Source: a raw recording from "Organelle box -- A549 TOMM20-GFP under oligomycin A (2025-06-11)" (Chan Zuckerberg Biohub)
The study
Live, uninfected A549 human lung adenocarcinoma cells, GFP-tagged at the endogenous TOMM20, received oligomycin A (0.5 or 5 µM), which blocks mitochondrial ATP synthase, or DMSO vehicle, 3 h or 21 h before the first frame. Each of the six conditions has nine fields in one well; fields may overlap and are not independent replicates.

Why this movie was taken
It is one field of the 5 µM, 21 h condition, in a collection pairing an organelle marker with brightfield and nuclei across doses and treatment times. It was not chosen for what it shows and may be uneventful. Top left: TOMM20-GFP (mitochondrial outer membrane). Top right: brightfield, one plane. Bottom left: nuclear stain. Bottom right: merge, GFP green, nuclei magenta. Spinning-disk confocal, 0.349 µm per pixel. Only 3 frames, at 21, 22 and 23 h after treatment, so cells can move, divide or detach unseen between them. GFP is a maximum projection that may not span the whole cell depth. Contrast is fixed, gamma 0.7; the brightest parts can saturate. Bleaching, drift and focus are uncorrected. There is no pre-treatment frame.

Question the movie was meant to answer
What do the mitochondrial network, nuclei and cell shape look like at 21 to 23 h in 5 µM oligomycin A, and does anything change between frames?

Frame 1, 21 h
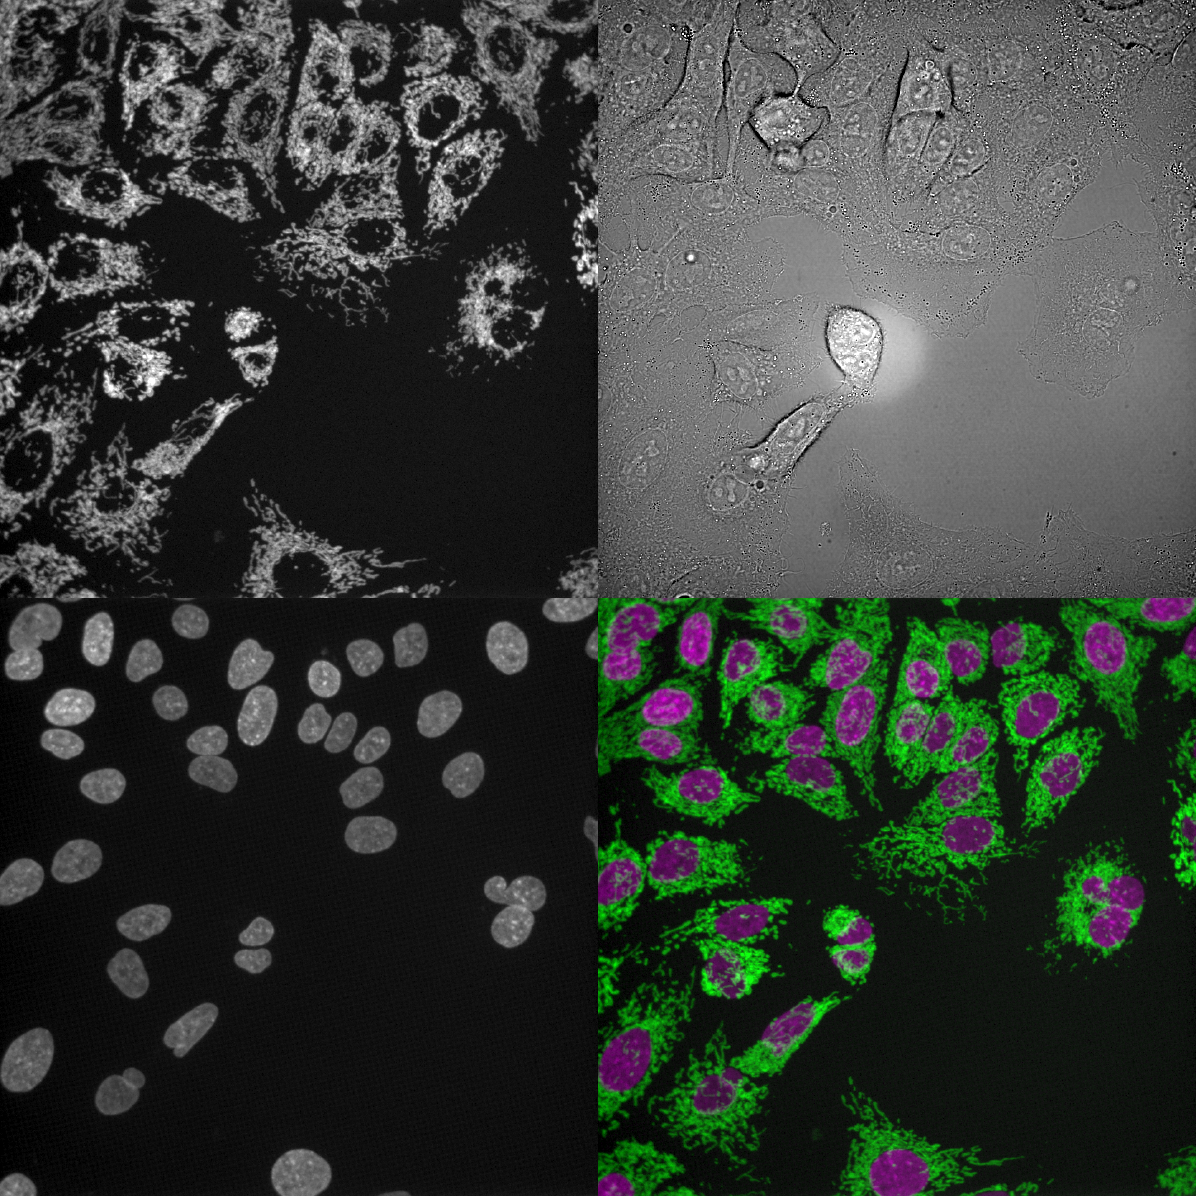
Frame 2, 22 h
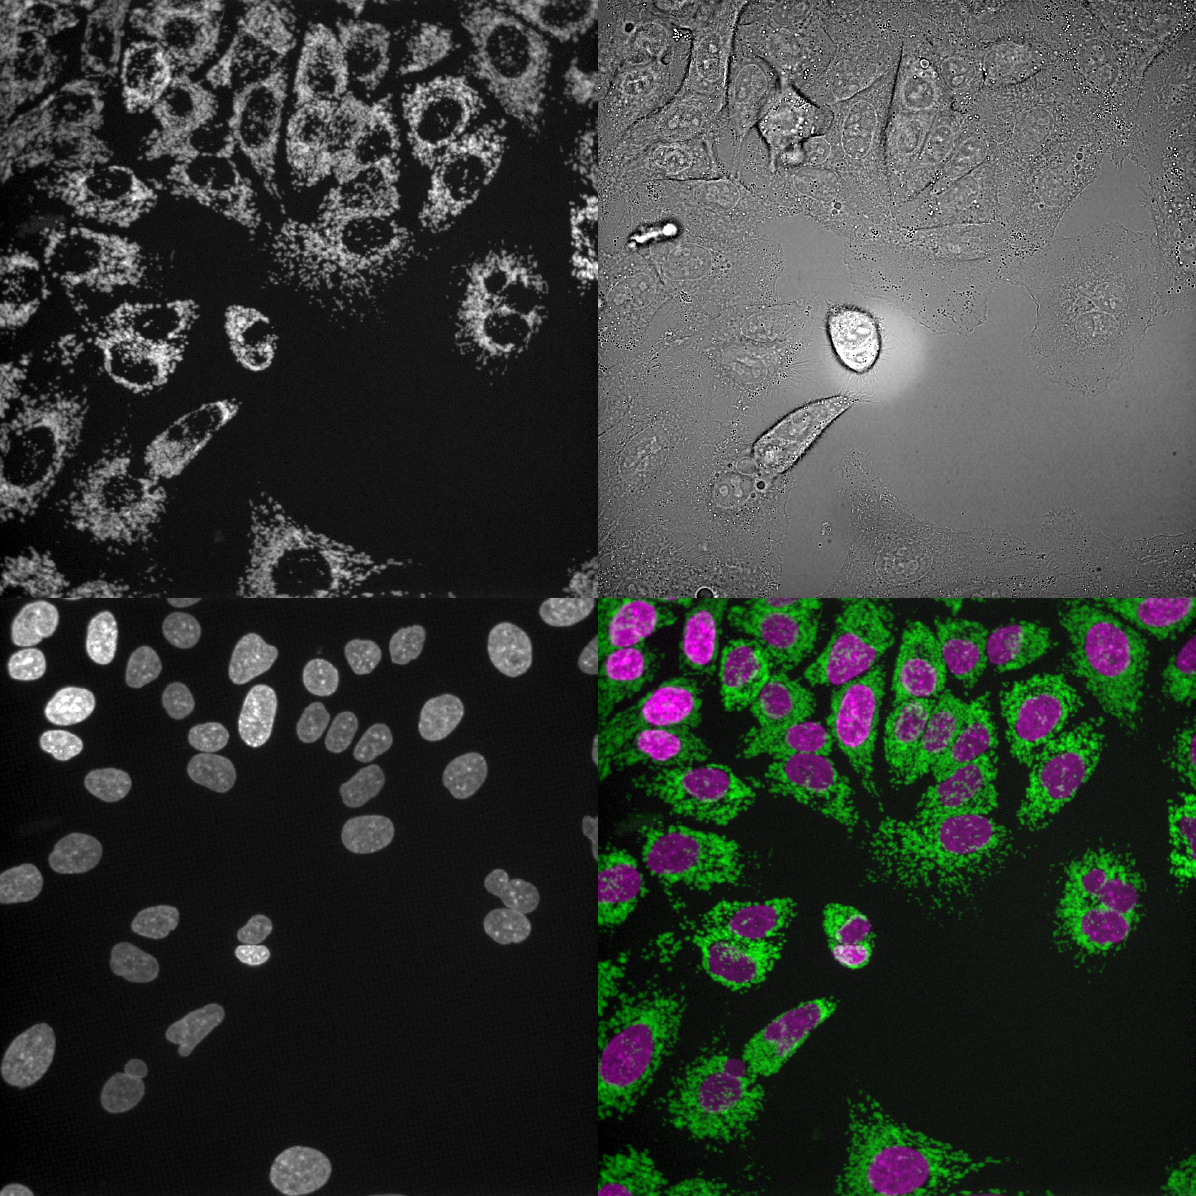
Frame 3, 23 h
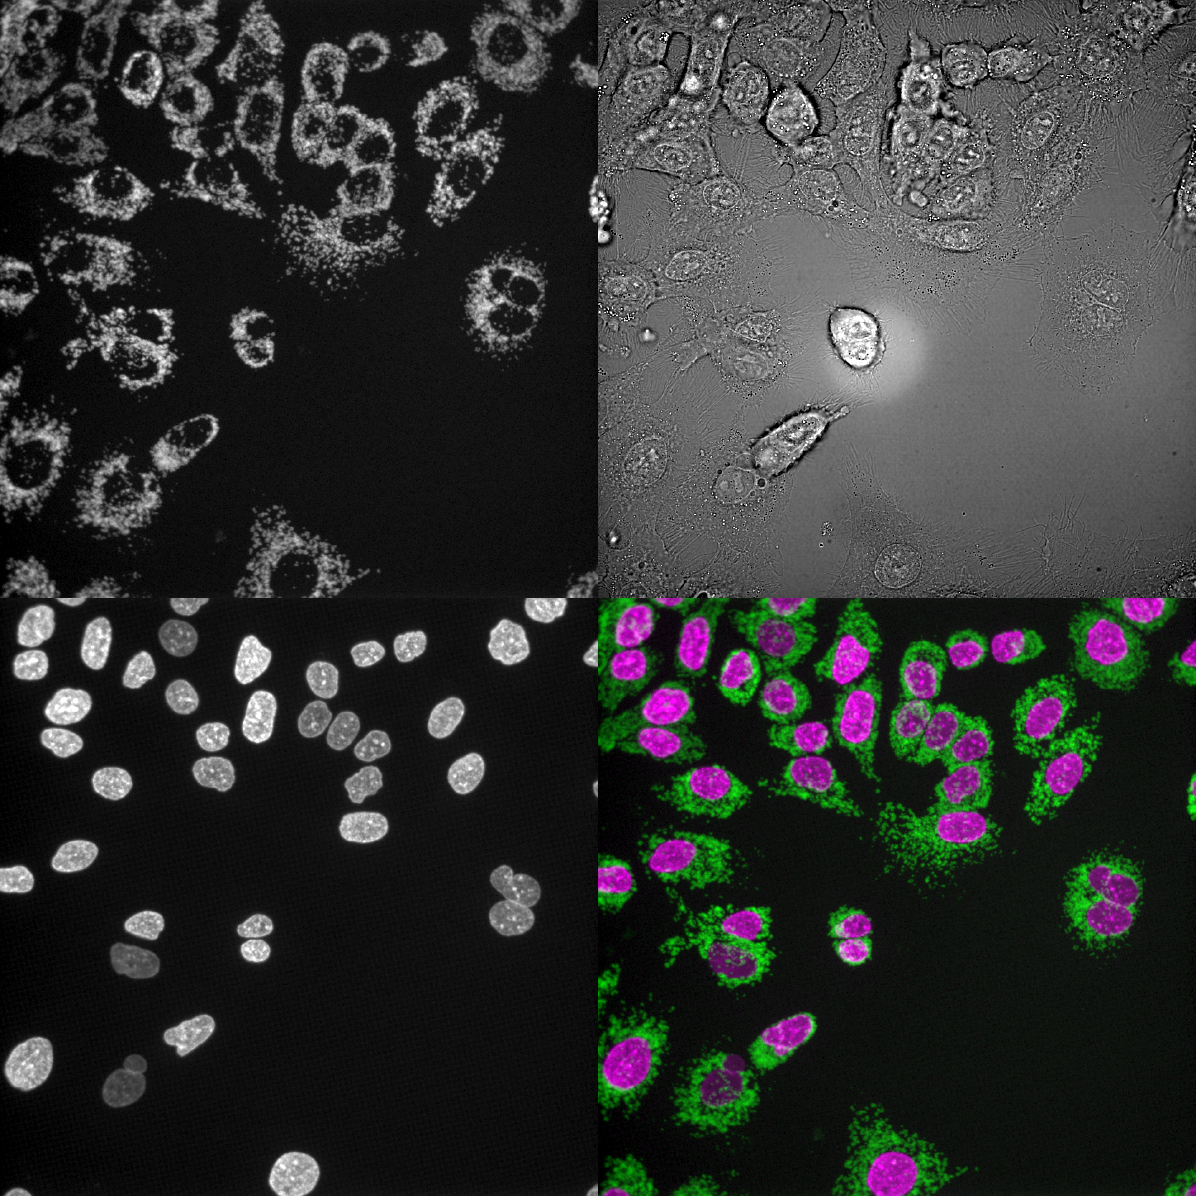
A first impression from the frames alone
A network that kept long tubules after 21 h of ATP synthase block breaks into short pieces within one hour. At 21 h most cells still have long tubules, and by 22 h nearly all show short rods and dots. ATP synthase has been blocked throughout, so the drug alone does not explain the timing. My notes record that vehicle fields also lose tubules early in the series. The likelier account is that A549 cells tolerate or adapt to the block, probably through glycolysis, and then meet a stress shared by all wells, such as light or stage conditions. Any first-frame comparison in this collection would then be safer than its later frames.

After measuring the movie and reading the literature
Mitochondria shorten during imaging, with drug and without
In cells given a drug that blocks mitochondrial ATP production, mitochondria are long threads at 21 hours and short pieces an hour later, but two fields of undrugged cells change the same way, one of them only weakly, so the filming session itself is the likelier main cause, though this was not tested directly.

The tests that would settle the cause could not be run: wells first imaged at 22 or 23 h, separate control of light, dye and temperature, and all nine fields of each condition. What follows is one field per well, two for well 03.

The observation holds. At 21 h in 5 µM oligomycin most cells carry long mitochondria; at 22 h the same cells carry rods and dots. The share of TOMM20 peaks on a straight run of at least 3.1 µm falls from 0.138 to 0.106, in about 22 of 28 matched cells (p=2.7e-4, optimistic because neighbourhoods overlap). Blurring raises this measure and dimming with noise hardly changes it. Maximum projection could hide tubules in thick cells, but the flat fan-shaped cell shows the break-up best. Not every measure agrees: the isolated-object median does not change in hour 1 and its 90th percentile rises.

In the main movie most nuclear shrinkage comes later. Nuclear area is unchanged in hour 1 (0.98) and falls to 0.82 in hour 2, while dye signal rises 1.70-fold. The GFP footprint does shrink slightly in hour 1, so some early retraction is possible.

The change is not confined to drugged cells. In hour 1 the measure falls in 3 of 3 oligomycin 21 h fields (82 of 106 cells) and 2 of 2 vehicle fields (36 of 55), but the time-matched DMSO 21 h field is not significant per cell (14 of 23, p=0.43). The 5 µM 3 h field does not fall, being short already. A stress shared by the wells and starting with imaging is the best account, about 70% likely. Light, dye, temperature and medium are untested as causes, and cells with brighter nuclei did not consistently lose more. Oligomycin may add to the loss: 23-30% in drug fields against 16-18% in vehicle, with no interaction test.

That cells 'kept' tubules through glycolytic adaptation is untested. The single 5 µM 3 h field was short at its first frame (0.092 against 0.167 in DMSO 3 h). If typical, the 21 h network was regained, but different wells are compared and no cell was followed.

The record has no paper and one search found none. Light damage to mitochondrial shape is known; PMC8161535 is the nearest paper opened. Oligomycin fragmentation at 24 h is reported in HepG2 (PMC10247858). What is left is a caution: in the fields opened, first frames look the safer comparison.

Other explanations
1. Oligomycin sensitises cells to the shared stress. For: pooled hour-1 drop 23-30% in three 21 h drug fields vs 16-18% in two vehicle fields; DMSO 21 h keeps more tubules by eye. Against: no interaction test was run, there are two vehicle fields, and DMSO 3 h reaches 36% by frame 3. About 40%; it can coexist with the main account.
2. Drug effect alone, late by chance. Against: DMSO 3 h falls significantly. But DMSO 21 h does not per cell, so not excluded for the 21 h set; about 8%.
3. Defocus, bleaching, display or projection. Against: controls move the metric the wrong way or hardly, and single rods are sharp in thin lamella at 22 h. A maximum projection could merge or hide tubules in thick cells, but less so in the flat fan cell. Raw z-stacks were not available. About 5%.
4. Cell retraction compacts the network. For: GFP footprint falls in hour 1 by 6% (main), 11% (DMSO 21 h), 15% (DMSO 3 h). Against: main-movie nuclei are unchanged (0.98) and the fan-cell lamella is still spread at 22 h. About 12% as main cause.
5. Cooling or medium change at the stage: part of the shared stress, untested. Cold fission is described at 15°C or below.

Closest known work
Nearest opened: PMC8161535 (passages): illumination swells and rounds mitochondria. Same: light alters mitochondrial shape. Differs: mitochondrial dyes and super-resolution over frames, not TOMM20-GFP over an hour.
PMC11853634 (passages): light-caused pearl-necklace mitochondria; red dyes, fibroblasts with restricted fission.
PMC10247858 (passages): 24 h oligomycin increased fragmented mitochondria in HepG2. Differs: here A549 are largely tubular at first exposure at 21 h in 5 µM (two fields).
PMC11235264 (passages): cold-induced fission and re-fusion.
PMC8114953 (passages): phototoxicity review.
PMC5346411 (abstract only): loss of membrane potential fragments mitochondria.
Left as new: only the description of this change in this dataset, in oligomycin and vehicle fields.

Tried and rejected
Segment and connected-object lengths: length-weighted object length falls in hour 1 in all six fields (main 86.6->67.5 px; DMSO 21 h 85.2->64.3), but is dominated by crowding and sometimes rises in frame 3; share of segments over 15 px falls in main (0.191->0.174) yet rises in DMSO 21 h (0.195->0.222). Isolated-object lengths disagree with the finding in part (p90 rises). Hessian elongation falls in both vehicle fields (DMSO 21 h 83% of 23, p=0.028; DMSO 3 h 74% of 34, p=0.001) but a 1 px blur gives a similar drop. Dye dependence: no consistent sign. A check failed on a code error. Not run: all nine fields of six conditions, a drug-by-time interaction test, a blinded score, tests on overlapping fields. The 5 µM 3 h field has no rise in nuclear dye (0.99x, 0.98x), so dye rise is not universal.

